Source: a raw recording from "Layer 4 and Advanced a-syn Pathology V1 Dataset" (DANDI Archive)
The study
Alpha-synuclein preformed fibrils, which seed Lewy-like aggregates, were injected into mouse primary visual cortex (V1), and neuronal calcium was imaged there in living mice months later. The collection covers layer 4 (Scnn1a-Cre:GCaMP8s mice, 3-6 months) and advanced pathology (Thy1-jRGECO1a mice, 11-13 months).

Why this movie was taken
It is one of many runs made to follow V1 activity, here a spontaneous run 5 months after injection in a Scnn1a-Cre:GCaMP8s mouse. The file does not say whether it received fibrils or was a control. Two-photon imaging shows GCaMP8s, mainly in layer 4 excitatory neurons; it brightens when they fire and does not label aggregates. Left: fluorescence, fixed contrast. Right: same field, dF/F above each pixel's 30th percentile in this clip, 0% (black) to +95% (white); fine speckle is noise, embossed edges are tissue motion. Excerpt of raw frames 482-1081 of 3000, recorded at 10 Hz; four averaged per frame (0.4 s), 150 frames, 0-59.6 s. Frames were downsized, rigidly aligned (shifts up to 4 px) and smoothed; brief events are blurred. No bleaching correction; scale not recorded; the view may be rotated or mirrored.

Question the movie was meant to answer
What spontaneous calcium activity, if any, do labelled V1 neurons show during this minute, and how is it distributed across cells and time?

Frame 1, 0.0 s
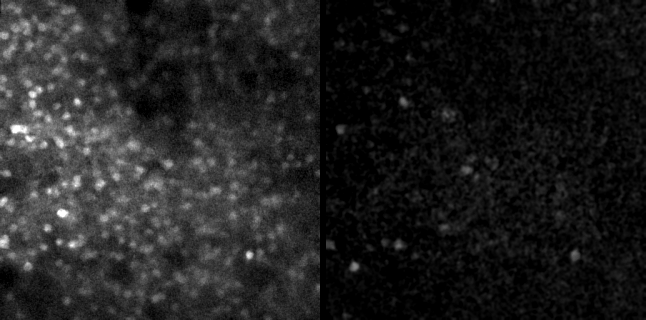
The labelled cells are mainly layer 4 excitatory neurons of mouse V1, small, densely packed cells that receive thalamic visual input and excite one another and the layers above, while unlabelled inhibitory neurons restrain them. When one spikes, calcium enters through voltage-gated channels and GCaMP8s brightens, then fades as calcium is cleared over a fraction of a second or longer. With no stimulus programmed, any firing should reflect recurrent and thalamic drive and the animal's arousal state. In other work, alpha-synuclein fibrils seed aggregates that disturb synapses and excitability, but this mouse's treatment is unknown, so the minute can only describe its activity.

At the start the network is mostly quiet with sparse firing: roughly ten scattered somata stand modestly above baseline, including one isolated neuron far from the dense cluster, while most visible cells do not. Resting brightness is a poor guide to firing. That isolated neuron is bright and active, yet another equally bright soma shows no rise, so it probably holds more indicator or steadily higher calcium. Labelled somata thin out around a dark zone, perhaps shadowed by a surface vessel or lying outside the labelled layer, so silence there cannot be read as inactivity.

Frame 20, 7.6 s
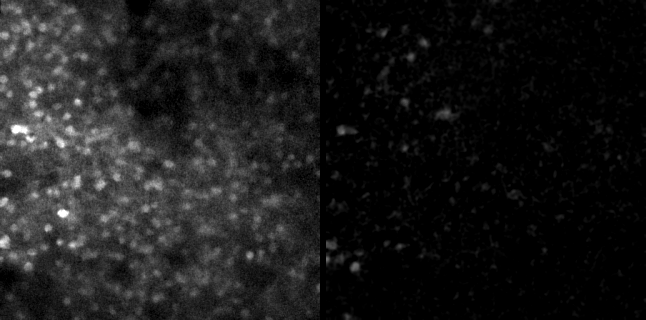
Activity stays sparse and is handed from cell to cell, with no network-wide burst. The isolated neuron loses its signal over roughly 4 s and a central one over about 6.5 s, while a neuron in the dense upper cluster rises by about 2.4 s. Another nearby, already weakly active at the start, peaks near 5 s, and a lower-margin neuron stays elevated almost throughout. The bright pair at the cluster's edge strengthens around 6.4 s. These different timings suggest that each cell is driven by its own mix of inputs, though slow signals cannot reveal spike-level synchrony.

Several cells stay elevated for seconds, longer than a single GCaMP8s transient should last, so they are probably firing repeatedly; slow focal drift could add to this.

The isolated soma is now much dimmer while the other bright one is unchanged, so much of its opening brightness was probably calcium. Brief field-wide brightening could be neuropil activity; the clearest embossing, near 3.2 s, marks a small sideways tissue shift.

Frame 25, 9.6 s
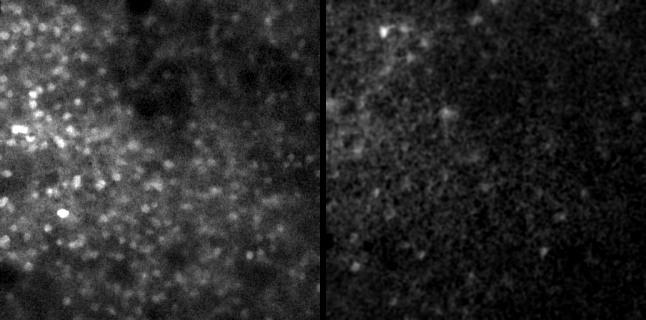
Activity shifts from a few cells firing independently toward a weak, diffuse rise shared across the dense cluster. Until about 8.8 s the pattern is unchanged in kind: the neuron near the dark zone stays elevated throughout, probably through repeated firing, while a neighbour in the cluster fades. The bright pair holds until 8.8 s, then loses its signal by 9.6 s.

At 9.6 s one neuron in the upper cluster, faintly active before, brightens sharply within a single 0.4 s step. A rise this fast and confined to one soma fits a short burst of spikes. At the same moment the space between somata gains about 15% in the upper cluster and almost nothing on the sparse side, as expected if many fine dendrites and axons gained calcium together.

The tissue shifted slightly at 9.2 s, so the mouse may have stirred. In other work locomotion drives layer 4 excitatory neurons mainly when there is something to see and leaves them largely unresponsive in darkness (PMC5030095); the lighting here is not stated. The soma pattern shows little change during the haze, which favours neuropil calcium over a focus change.

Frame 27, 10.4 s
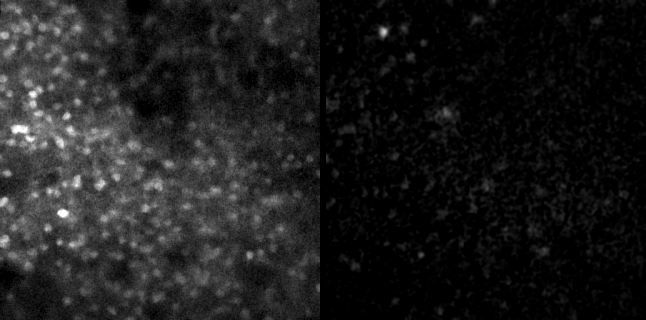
The shared rise in calcium signal does not last: the haze between somata in the dense cluster fades by 10.0 s and is gone by 10.4 s, leaving only a few active cells. A brief synchronous volley in dendrites and axons would decay this fast as calcium is pumped out. The somata keep their sharpness and relative brightness while the haze comes and goes, and the background settles only a few percent below its usual level, as in earlier quiet moments. Neuropil activity is therefore the likelier source, although a small focus change just after the movement cannot be excluded. In other work V1 neuropil fluctuates coherently over hundreds of micrometres while individual somata share little of that signal (PMC5519560), which matches the few cells that light up here.

The upper-cluster neuron behaves differently. It stays bright through 10.4 s while its surroundings darken, which supports real somatic calcium, probably from a burst of several spikes or continued firing rather than one spike. The neuron beside the dark zone also remains modestly elevated, with a diffuse halo that may be its nearby processes or out-of-focus neuropil. Most other somata are near baseline, so activity is sparse again.

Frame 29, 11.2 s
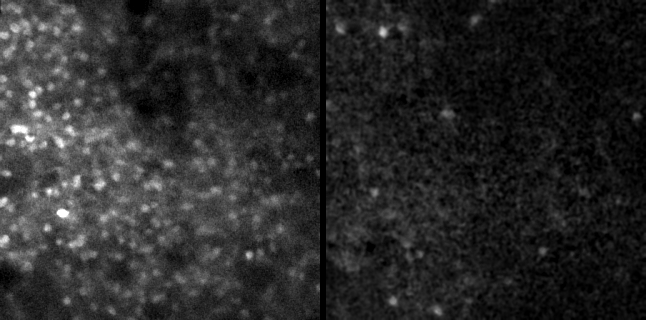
The network stays sparse, but a few more neurons become active by 11.2 s, scattered rather than clustered: one at the outer edge of the upper cluster, two at the far lower margin and one well away on the sparsely labelled side. A cell within the dense cluster appears at 10.8 s and persists. Each rise is modest and confined to a soma, consistent with a few spikes. Their similar timing hints at a shared weak drive, perhaps arousal.

The upper-cluster neuron remains elevated for a second or more after its onset, which favours continued firing. The neuron beside the dark zone also persists, still with a soft, diffuse edge, so part of its signal may lie in its processes or just outside the focal plane.

Diffuse haze returns, strongest away from the dense cluster at 10.8 s, then over it at 11.2 s. A small tissue shift at 10.8 s means that a focus change could explain some of the weaker new somata; neuropil calcium remains possible for the haze.

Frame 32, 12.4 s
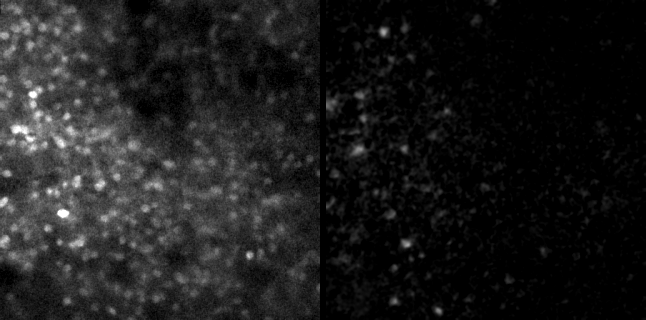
Firing recruits a loose group of neurons within the dense cluster. By 11.6 s, several separated somata rise together, including one beside the brightest group of cells and one in the cluster's lower part, and others join by 12.0 s. Most stay elevated at 12.4 s, though weaker. Near-simultaneous onset with slow decline fits shared recurrent or thalamic input driving a few spikes in some cells, while most neighbours stay near baseline.

The haze peaks over the cluster at 11.6 s, at roughly 12% above its usual level, then nearly vanishes by 12.4 s, while the sparsely labelled side stays slightly dark. The somata keep their sharpness and relative brightness throughout, so a brief neuropil volley confined to the densely labelled tissue explains this better than a focus change, though a slight tilt cannot be excluded. Somata that outlast the haze remain the best evidence for real firing.

The upper-cluster neuron and two lower-margin cells persist, suggesting repeated spikes. The neuron beside the dark zone weakens after its long active period, and the rise on the sparse side largely disappears.

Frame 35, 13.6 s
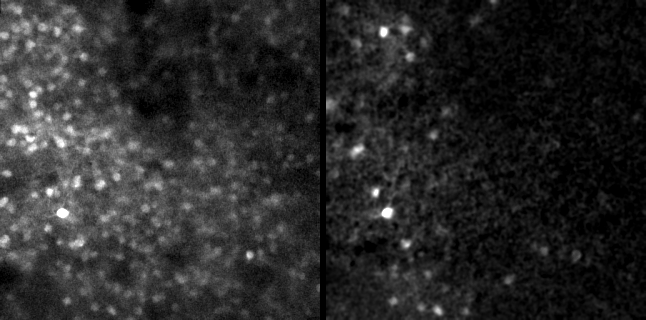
A set of neurons begins firing together after a brief lull, led by two neighbours in the lower cluster. At 12.8 s the earlier recruited group has mostly faded. At 13.2 s the cell first seen at 10.8 s brightens again beside the brightest cell in the field, which also rises, and both climb steeply by 13.6 s. About two dozen somata, in both upper and lower cluster, gain clearly while only a few lose, which fits shared drive to a small part of the population and is unlike a focus shift, which makes some cells brighter and others dimmer.

The brightest cell first lights as a rim, at about 45% against 37% in its centre, and fills within 0.4 s to saturate the scale. Calcium entering through the membrane would raise the cytoplasm first. The bright centre suggests that some indicator lies in the nucleus, where calcium signals are slower (PMC10060165). Thin processes leaving the soma also appear to brighten at 13.6 s, as if spikes were carrying calcium into its dendrites. This is the bright soma earlier judged silent, so stored brightness does not mean a cell cannot fire.

Haze returns at 13.2 s, then concentrates over the cluster. Dark patches beside somata point to slight movement, so the weakest rises remain doubtful.

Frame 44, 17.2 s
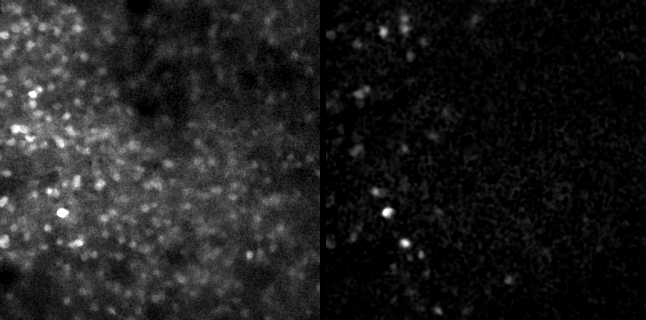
Firing continues in a few lower-cluster neurons whose time courses drift apart, with no network-wide recruitment. The brightest cell stays strongly elevated for all 3.6 s, far longer than one GCaMP8s transient should last, so it is probably firing repeatedly, although indicator in its nucleus could prolong the signal. Its smaller neighbour dips at 14.4 s, recovers by 14.8 s and then declines. A third soma below them, already modestly active since about 11.6 s, dips at 14.8 s, climbs to its peak by 16.0 s and remains bright. They rose together at 13.2-13.6 s and then followed different courses, as expected if shared input starts the bout and each cell's own inputs sustain it.

Elsewhere, the upper-cluster neuron persists but weakens, and the cells at the bright group's edge fade, as spiking probably slows. A new soma rises at about 16.0 s above that group, and an adjacent one is clear by 16.8 s.

Haze returns at 14.8 s with dark patches in the same places as at 13.6 s, so slight tissue displacement probably recurs; the small neighbour's rebound may be partly focal. The lasting signals survive after the haze clears, so they are more secure.

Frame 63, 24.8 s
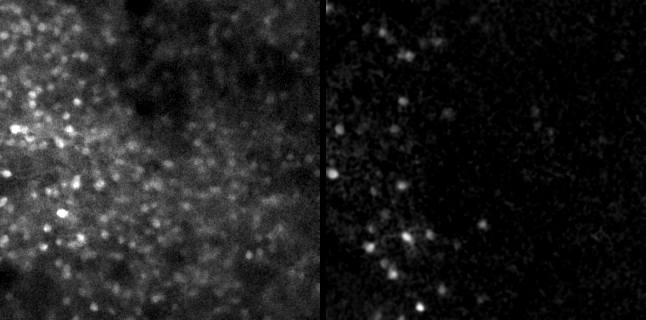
The lower-cluster bout ends, and after a lull a new, broader set of neurons becomes active. The brightest cell declines from 17.2 s to a weak signal by 19.6-20.8 s. The soma below it outlasts it slightly, then fades by 20.8 s. This decline over seconds is slower than clearance after one spike, so firing probably tapered off, though nuclear indicator could lengthen the brightest cell's tail.

During the lull, a soma beyond the lower cluster flashes at 20.0-20.8 s and is gone by about 21.5 s, the clearest isolated short event so far and probably one brief burst. One neuron in the bright group rises from 20.8 s, peaks near 22.0 s, stays strong to 23.6 s and weakens by 24.8 s, suggesting sustained firing of its own.

Between 23.6 and 24.8 s about twenty scattered somata brighten, most strongly in the lower cluster and along its outer edge, and almost none dims. Two at the lower margin were already weakly active. The strongest lies just beside the earlier third soma and is a different neuron. Shared recurrent or thalamic drive, perhaps with arousal, could recruit such a subset. Haze is weak and the soma pattern steady at 24.8 s, so these rises are credible.

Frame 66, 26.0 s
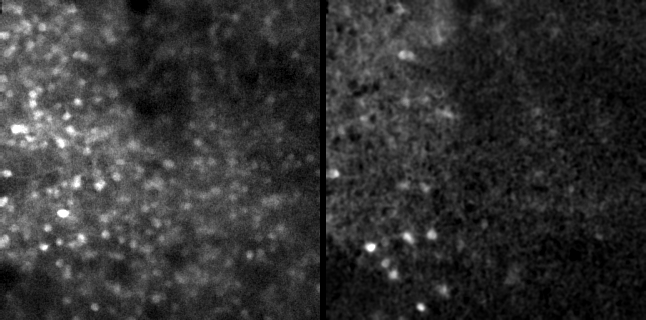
The recruited neurons in the lower cluster keep firing while much of the rest of the set drops out. About seven somata near the lower margin remain elevated through 26.0 s. One at the outer edge dips at 25.2 s and then becomes the strongest, while the previous leader weakens and its neighbour brightens by 26.0 s. These different courses suggest a shared onset followed by separate spike trains. The background around most of them stays dark, so their signals are fairly secure.

Elsewhere, a soma near the bright group and an isolated one beyond the lower cluster fade, as expected if spiking stops and calcium is cleared. A neuron at the cluster's edge persists, as does an adjacent pair in the upper cluster.

Haze builds at 25.6 s and jumps at 26.0 s over the upper and middle cluster, with dark patches beside somata. Movement or a focus change probably contributes heavily, though arousal-driven neuropil calcium could accompany it; weak new rises there remain doubtful.

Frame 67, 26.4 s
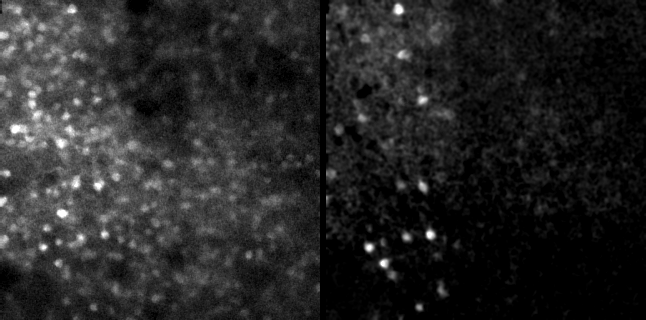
The network's activity appears to broaden again as more neurons join those already firing in the lower cluster, but the tissue is also moving. Within a single 0.4 s step, one soma at the far upper end of the dense cluster and another in its middle climb well above baseline, and one of a pair between the middle and lower cluster strengthens. In the lower group, two neurons brighten sharply, the previous leader holds its level and several cells at the lower margin weaken.

Across all labelled somata nearly as many have dimmed as have brightened over the last second, unlike the almost one-way rise at 24.8 s. That mixture is what a change of focal plane would produce, so weak gains and losses cannot be read as firing or clearance. The few strongest cells rise by 40% or more on a darkening background; these probably fired short bursts, perhaps in an aroused moment when the mouse moved.

The haze clears from the middle and lower cluster but lingers in the upper cluster. Dark patches beside the bright group deepen, and the edge neuron's sudden drop may be partly focal.

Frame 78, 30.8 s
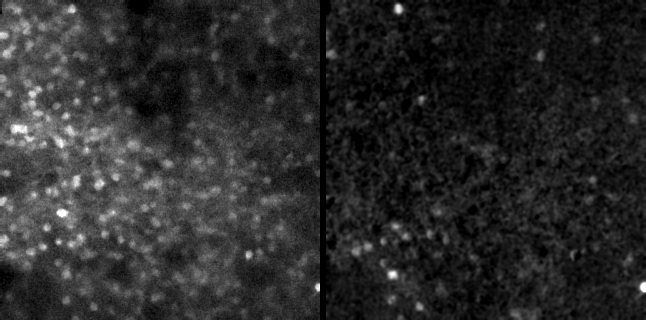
The second wave subsides over a few seconds while the tissue shifts more than at any other time in the clip. From 26.8 s many somata blur and dim together, and between 28.4 and 30.4 s the field is displaced by up to nearly half a soma width, so this shared fade says little about spiking. The soma in the middle of the cluster fades gradually and the one at the far upper end stays bright, probably by firing repeatedly. In the lower cluster the 26.4 s leader declines steadily to about 29.6 s. A different soma, at the lower margin, dips at 28.0 s, rises from 28.4 s and is the strongest there at 30.8 s, which fits separate spike bursts, although movement could add to its swings.

A neuron at the field's edge, present but dim since the start, begins to brighten at 28.4 s and becomes one of the brightest cells by 30.8 s. It remains bright after the sideways shift has reversed, and a thin process lights up at its base. It therefore did not simply move into view; sustained firing is the best explanation, with a focus change possibly helping at onset. Two modest rises on the sparse side at 30.8 s appear just as the tissue settles, so they may be refocused structure.

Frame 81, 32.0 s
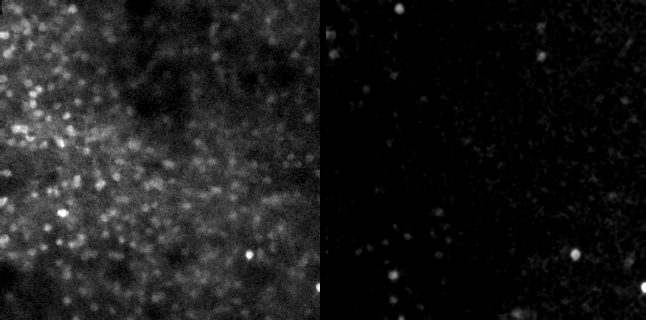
An isolated neuron far from the dense cluster starts firing while the rest of the network appears to quieten. It is probably the cell that was active at the start. At 30.8 s it shows only a thin crescent, perhaps from tissue displacement, but by 31.6 s it is a full bright soma, and it stays so at 32.0 s. It rises over about a second while its surroundings darken, so it is probably firing several spikes rather than gaining brightness from a focus change.

In the lower cluster, the leading neuron declines and most of its weaker companions nearly vanish by 32.0 s. Spiking may be slowing, but the background over the whole cluster also drops well below its usual level from 31.6 s, so a focus or brightness change probably exaggerates this shared fade.

The neuron at the far upper end remains elevated but weaker. On the sparse side, a pair of somata persists through the dimming, but several spots in line with it appeared with the same shift of the tissue, so firing there stays doubtful. The edge neuron stays bright although the sideways shift is over, which supports sustained firing.

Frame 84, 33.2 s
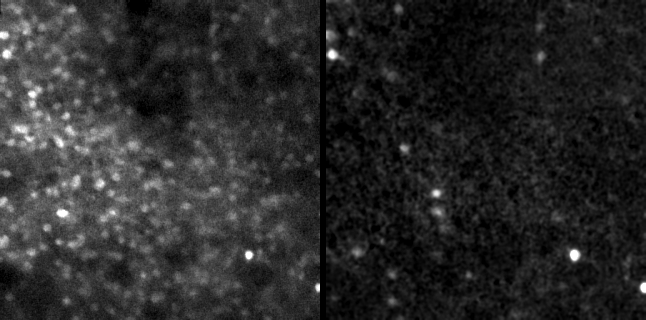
Firing moves to a new, scattered set of neurons as the earlier leaders fall quiet. The far-upper-end neuron and the lower-cluster leader fade to weak signals by 32.8-33.2 s. The background is recovering from its dip over the same period, so their decline is probably real: spiking slows and calcium is cleared.

At the outer edge of the upper cluster, a neuron that was nearly dark at 32.4 s climbs to one of the strongest signals by 33.2 s, fitting a burst of several spikes. Near the dense cluster's inner border, one soma emerges at 32.8 s and is bright at 33.2 s, while its already weakly active neighbour strengthens. Another soma between them and the upper cluster appears at 33.2 s. This loose timing could reflect shared input, but these rises far exceed the even, field-wide background recovery, which probably reflects focus or brightness more than neuropil firing.

The isolated neuron brightens further and stays strong, supporting sustained firing. One of the sparse-side pair also persists.

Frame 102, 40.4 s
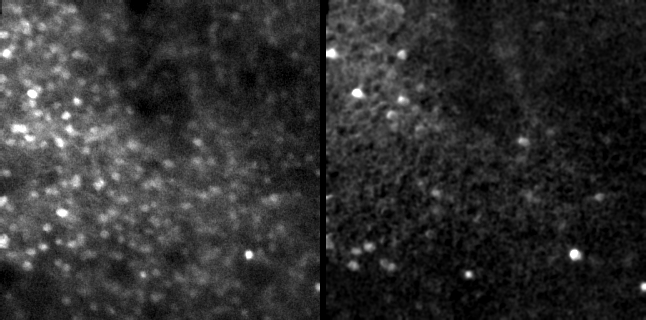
Sustained firing in a few neurons gives way to stronger activity in the upper cluster. The isolated neuron and the one at the upper cluster's outer edge stay bright for all 7 s, best explained by repeated spiking, while the soma at the dense cluster's inner border fades slowly.

In the lower cluster, a margin neuron and a separate soma beyond it become bright by 35.6 s, and another margin neuron follows by 36.8 s. All are still elevated at 40.4 s, though the margin cells weaken, so firing there probably tapers.

By 40.4 s, a previously weak upper-cluster soma brightens strongly and several neighbours stand out, consistent with spike bursts under shared local or arousal-related drive. Diffuse signal rises there too, possibly neuropil calcium, but embossing shows tissue movement, which could contribute and exaggerate the weaker rises. On the sparse side, one soma appears by 39.2 s and another at 40.4 s, so any recruitment is not confined to the dense cluster.

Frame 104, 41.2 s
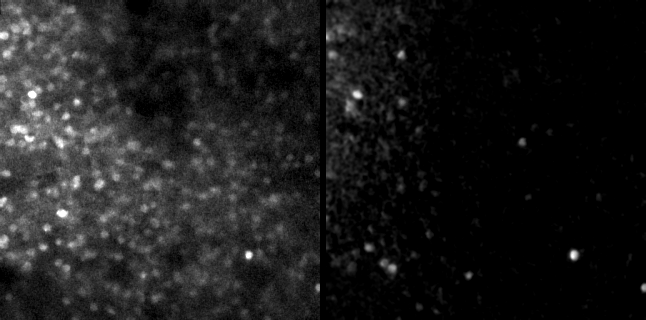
The upper cluster's stronger activity does not last: within 0.8 s it shrinks to a few neurons, and several long bouts elsewhere drop at the same moment. The leading soma stays bright through 41.2 s, so it is probably still firing, while the cell near the cluster's far edge weakens sharply and the neighbours toward the inner border fade or nearly vanish. The inner-border neuron active since 33 s falls from strong to near baseline, and the bright neuron at the field's edge dims.

At 40.8 s the somata look doubled and heavily embossed, so the tissue moved within that 0.4 s average. By 41.2 s the background is low over the sparse side but not the upper cluster, and the relative brightness of somata has changed across the field, which points to a new tilt or focal plane. The recruitment at 40.4 s was therefore probably exaggerated by movement, and these joint fades need not mean that spiking stopped.

At the lower margin, an adjacent pair stands out more clearly despite the darker background, consistent with renewed spikes, while two neighbours fade. The isolated neuron remains strong, supporting continued firing. One sparse-side soma also survives. A diffuse patch beside the upper-cluster leader is new and could be a neighbour or displacement.

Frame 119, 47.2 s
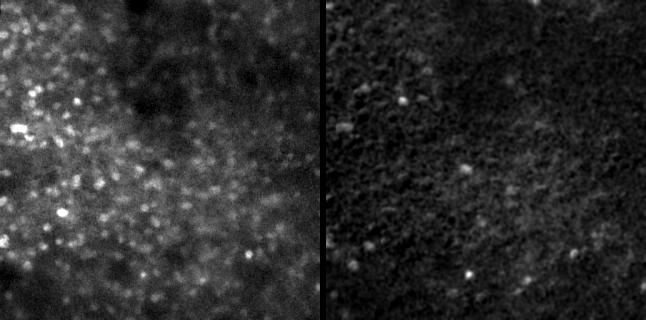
The sustained firing that dominated the previous seconds winds down, and a few other neurons take over. The isolated neuron fades from 41.2 s to a weak crescent by 46.4-47.2 s, much slower than clearance after one spike, so its firing probably tapered; the crescent suggests that displacement now distorts what remains. The upper-cluster leader weakens by 42.4 s and is nearly gone by 45.2 s, and the lower-margin pair also fades.

The soma beyond the lower cluster dips almost to baseline at 43.2-44.0 s, then is strongly bright by 45.2 s and eases by 47.2 s. It far exceeds its surroundings, fitting a fresh spike burst. A central neuron appears by 45.2 s and strengthens by 47.2 s. An inner-border neuron beside the upper cluster, not the lower one active from 33 to 40 s, brightens with some ups and downs. It also fired in the opening seconds, and both cells are probably spiking repeatedly.

Haze spreads across the field at 47.2 s with heavy embossing, so movement or focus probably contributes; new weak rises there are doubtful, though arousal-driven neuropil calcium remains possible.

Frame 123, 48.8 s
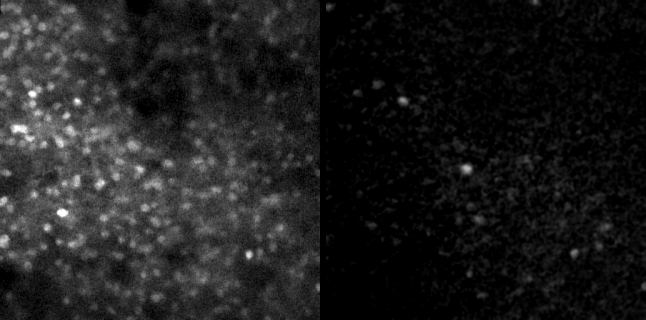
Firing contracts to a few neurons, with one strengthening as another shuts down. The soma beyond the lower cluster loses its signal steadily, from bright at 47.2 s to faint by 48.4-48.8 s. This fade over little more than a second fits calcium clearance after its burst, with few or no new spikes. The central neuron dips at 47.6-48.0 s, then brightens to become the strongest by 48.8 s. Because the background is darker than at 47.2 s, that rise is probably renewed spiking, although motion may deepen the dip. The inner-border neuron stays elevated, suggesting continued firing.

The field-wide haze collapses within 0.4 s, and weak lower-margin somata disappear with it. The relative brightness of inactive somata hardly changes as it goes, so a brief neuropil volley is possible, while the uneven darkening over the lower cluster leaves tilt or focus open too. The isolated neuron becomes a rounder, still modestly elevated soma, so its earlier crescent was largely displacement and some calcium signal remains.

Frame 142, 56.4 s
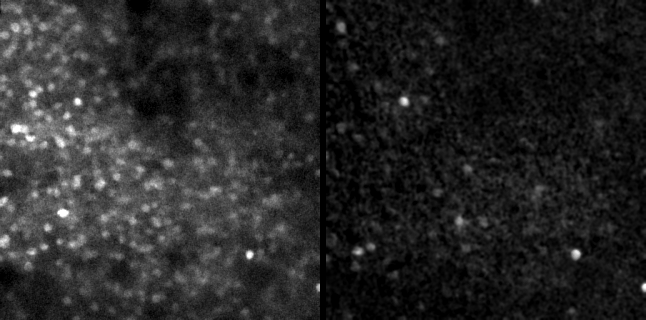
The isolated neuron begins its third active period just as the central neuron's bout ends. The central neuron strengthens until 51.2 s, loses almost half its signal by 52.8 s and lingers weakly to 56.4 s, as expected if spiking slows and calcium is cleared. The isolated neuron, near baseline from 50.0 to 52.8 s, becomes a full bright soma by 54.0 s and stays so. A fast onset with this plateau fits repeated spiking. Return to baseline between bouts suggests intermittent drive to a responsive cell rather than permanently raised calcium.

The edge neuron, almost faded by 48.8 s, climbs again from about 50 s and is bright from 51.2 s while the field shows little sideways shift, so this is probably a second bout of firing. A second soma beyond the lower cluster, farther out than the first, rises at 50.4 s, peaks near 51.6 s and fades over the next few seconds.

The inner-border neuron dims slightly at 52.8 s and recovers, probably firing throughout. From 54.0 s, a few lower-margin cells, a close pair below the central neuron and a far-upper-end soma rise modestly. Shared arousal could recruit them, but small tissue shifts and a later field-wide brightening leave the weakest doubtful.

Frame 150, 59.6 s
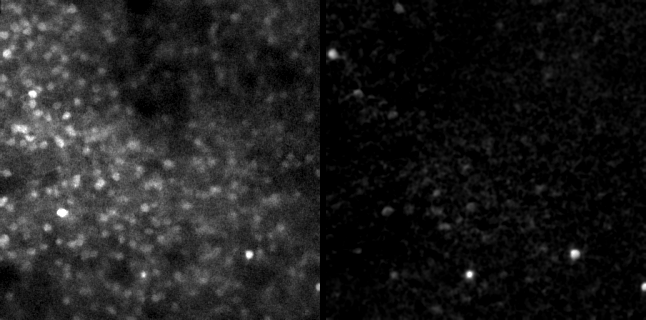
Firing changes hands once more: the inner-border neuron ends its long bout as a soma beyond the lower cluster becomes active. The inner-border neuron is strong at 56.8 s, weak by 57.6 s and absent by 58.4 s, as expected if spiking stops and calcium is cleared. The soma beyond the lower cluster is faint at 56.8 s, bright by 57.6 s and still bright at 59.6 s despite a darker background, fitting repeated spikes. The neuron near the upper cluster's outer edge that fired from 33 to 40 s returns by 57.6 s, and its dip at 59.2 s may be focal. One lower-margin cell flares near 57.2 s and fades.

The isolated neuron stays active, with a dip and recovery, and the edge neuron stays bright. Other lower-margin cells fade as the field-wide haze collapses, so focus may exaggerate their decline. The brightest cell's weak crescent at 59.6 s is probably displacement.

Over this minute, sparse, staggered bouts lasting seconds predominate: about 3% of detected somata are strongly raised at a typical moment and never more than about 7%. Loose co-activation occurs, but no network-wide burst. Without treatment status or controls, this pattern cannot be linked to alpha-synuclein.

